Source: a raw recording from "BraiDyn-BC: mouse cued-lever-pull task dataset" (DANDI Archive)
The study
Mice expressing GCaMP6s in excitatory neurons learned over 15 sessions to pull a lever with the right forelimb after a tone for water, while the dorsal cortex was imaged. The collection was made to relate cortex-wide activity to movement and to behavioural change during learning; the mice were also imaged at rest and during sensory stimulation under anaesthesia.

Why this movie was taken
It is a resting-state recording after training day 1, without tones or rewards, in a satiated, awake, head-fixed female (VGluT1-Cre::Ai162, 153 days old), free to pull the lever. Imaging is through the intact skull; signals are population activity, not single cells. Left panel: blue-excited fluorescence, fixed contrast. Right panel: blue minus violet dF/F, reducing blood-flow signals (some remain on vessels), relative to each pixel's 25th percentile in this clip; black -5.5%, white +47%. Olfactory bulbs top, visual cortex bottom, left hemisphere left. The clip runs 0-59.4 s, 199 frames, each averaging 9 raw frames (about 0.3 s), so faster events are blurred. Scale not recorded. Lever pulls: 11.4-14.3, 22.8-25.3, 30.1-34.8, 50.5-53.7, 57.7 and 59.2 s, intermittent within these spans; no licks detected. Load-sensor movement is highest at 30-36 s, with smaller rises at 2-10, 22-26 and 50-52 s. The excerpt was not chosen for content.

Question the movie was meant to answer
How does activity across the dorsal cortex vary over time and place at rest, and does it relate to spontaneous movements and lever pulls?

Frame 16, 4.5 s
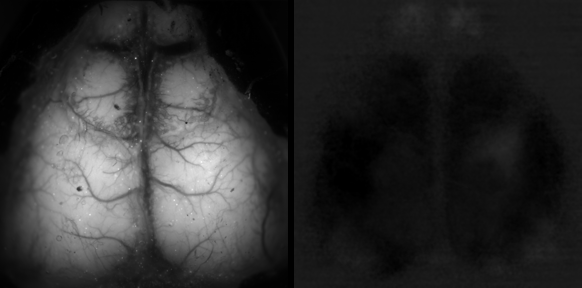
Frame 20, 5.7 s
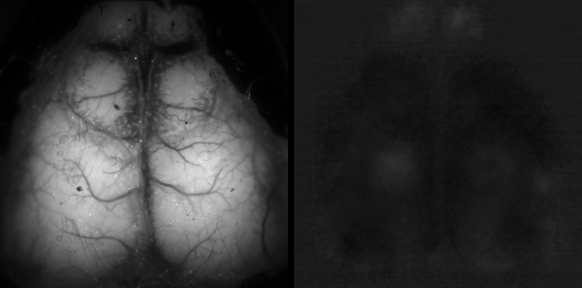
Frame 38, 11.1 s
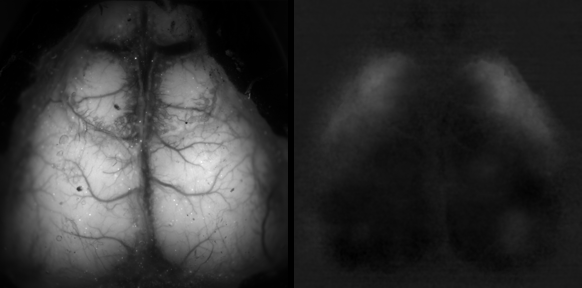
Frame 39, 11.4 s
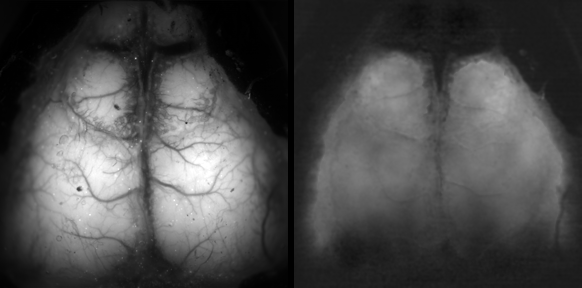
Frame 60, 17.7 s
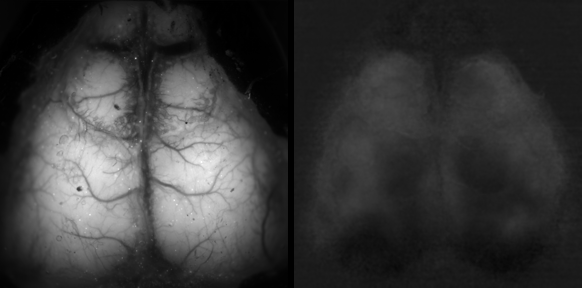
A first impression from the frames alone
Surges within clusters are spaced a nearly constant 1.5-2.1 s apart. Frames: the 14 surge times give intervals of 2.1, 1.8, 2.1, 4.5, 3.0, 3.6, 2.1, 23.7, 1.8, 1.5, 6.3, 4.2 and 1.8 s. Seven of 13 fall between 1.5 and 2.1 s and none is shorter. The notes give only a mean rate, which hides this spacing. Inference: the network may need about 1.5 s to recover before it can ignite again, or a slow rhythm of roughly 0.5 per second may come and go with state. The number is small, times are good only to 0.3 s, and surges closer than about 1 s could merge because of sensor decay.

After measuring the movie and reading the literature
Cortex-wide flashes: short pause possible, no clock
In one resting mouse nearly the whole top of the brain's cortex flashed 14 times in a minute, never twice within 1.5 seconds, but the flashes were not evenly spaced and the apparent minimum pause is only modestly supported.

Regular spacing repeats in 0 of 1 testable movie, and the deciding test, surge detection in raw 30 Hz frames, could not be run. The surges themselves are real: 14 in 59 s, each brightening most of the dorsal cortex by 9-28 dF/F points per frame, with little change in the bulbs, background or image position.

The reader's intervals are right: 7 of 13 at 1.5-2.1 s, 0 of 13 shorter. 'Nearly constant' is not. Six of 13 are 3.0 s or longer; active-stretch intervals have CV 0.51, and calling the short ones 'within clusters' selects them by the property reported. With a 1.2 s dead time random timing gives 7 of 12 in that window 12% of the time, or 21% if the window is chosen after looking. No common clock fits (P=0.32) and autocorrelation near 2 s is 0.08. The best evidence for regularity, a CV of 0.38 at a looser threshold (P=0.006 and 0.04 for dead times 0.6 and 0.9 s), still fits a 1.2 s dead time (P=0.20).

A minimum gap is modestly supported. In active stretches 0 of 12 gaps are under 1.5 s (P=0.004 memoryless, 0.02 with a 0.6 s dead time, 0.07 with 0.9 s), but over the whole clip these become 0.02, 0.08 and 0.20. Averaging nine frames and sensor decay hide close pairs: simulations missed 39-48% at 0.6 s and 17-26% at 0.9 s. The second mouse has a 1.2 s interval (0.9 s loosely), and detection there is weaker. A dead time near 0.9 s fits both (pooled P=0.20). The excerpt covers one minute per mouse.

That the gap is network recovery is untested. The signal dips after 11 of 13 surges (P=0.048, uncorrected), yet 10 of 13 were already below baseline beforehand, and size and wait are unrelated.

The idea is not new. Steinmetz et al. (PMC5604087, opened) describe large, brief, bilateral flashes in GCaMP6 mice with 'characteristic periodic spacing', a 0.5-1 s refractory period and 0.1-0.5 Hz rate. Ours share size, brevity and rate. The source paper cites that work and says its animals show no such activity, in Fig. S2, which I could not see. Varied maps (median r 0.43) fit resting slow waves better. Identity stays open.

Verdict: intervals confirmed in one clip, constancy not; a pause near 1 s is plausible, partly confounded by detection, and already known in kind.

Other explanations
1. Minimum gap made by 0.3 s averaging, sensor decay and the detector. For: 26-48% of simulated pairs at 0.6-0.75 s and 9-26% at 0.9-1.2 s are missed for this mouse, over half for the second. Against: in a check the full simulated chain with dead time 0-0.9 s gives P 0.01-0.04 in this mouse. About 20%.
2. Chance with no special spacing beyond that. Cannot be excluded: using the whole clip and a 0.6 s dead time, P=0.08. About 10%.
3. Slow rhythm near 0.5 Hz that comes and goes. For: 7 of 13 intervals at 1.5-2.1 s, best period 1.94 s, CV 0.38 at a looser threshold. Against: clock P=0.32, autocorrelation 0.08, intervals of 3.0-6.3 s inside active stretches, no repeat in the second mouse. About 8%.
4. Motion, light or respiratory artefact. Against: background and bulbs barely change, shift up to 0.15 px, maps vary by area. Aliased respiration was not testable. About 2%.

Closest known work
PMC5604087 (Steinmetz 2017, opened), nearest: large brief flashes in GCaMP6 mice by LFP and widefield imaging, nearly always bilateral, with 'characteristic periodic spacing (refractory period of ~0.5-1 s, overall rate ~0.1-0.5 Hz)'. Same: size, brevity, bilaterality, rate (0.23 Hz here), short minimum gap. Different: VGluT1-Cre::Ai162 is not in its incidence tables; its events were stereotyped in shape and largest antero-laterally, while maps here vary. Left as new: only a description of such events in this line, with a minimum of 1.5 s in one clip and 1.2 s (0.9 s loosely) in another, not shown to differ from the published gap.
PMC5401891 (Shimaoka 2017, opened at passages): waves recruiting at least 50% of cortex, in recurring motifs, from anaesthesia toward waking, mean 2.35 Hz. Same: cortex-wide events with several maps. Different: barbiturate, voltage sensor, faster rate.
Not opened, abstracts only: PMC10015011, PMC5550430. Daigle 2018 (PMC6086366) is not in the open collection.

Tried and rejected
Nearly constant spacing: CV 0.51, rejected as stated. Common clock: P=0.32. A 1.5 s floor beyond this clip: fails in rec_16130853 (1.2 s; 0.9 s loosely). Load or lever pulls driving surges: P=0.65, 0.13. Amplitude predicting next interval: rho 0.24, P=0.42; interval predicting amplitude: rho -0.42, P=0.16. A surge-specific dip: 11 of 13 but P=0.048 uncorrected, and 10 of 13 already below baseline before. Motion, flicker, repeated frames: not supported. Map comparison in rec_16130853 mixed strict surges with other peaks and is not used. Not run for lack of data: raw-rate detection, pupil, video, respiration.

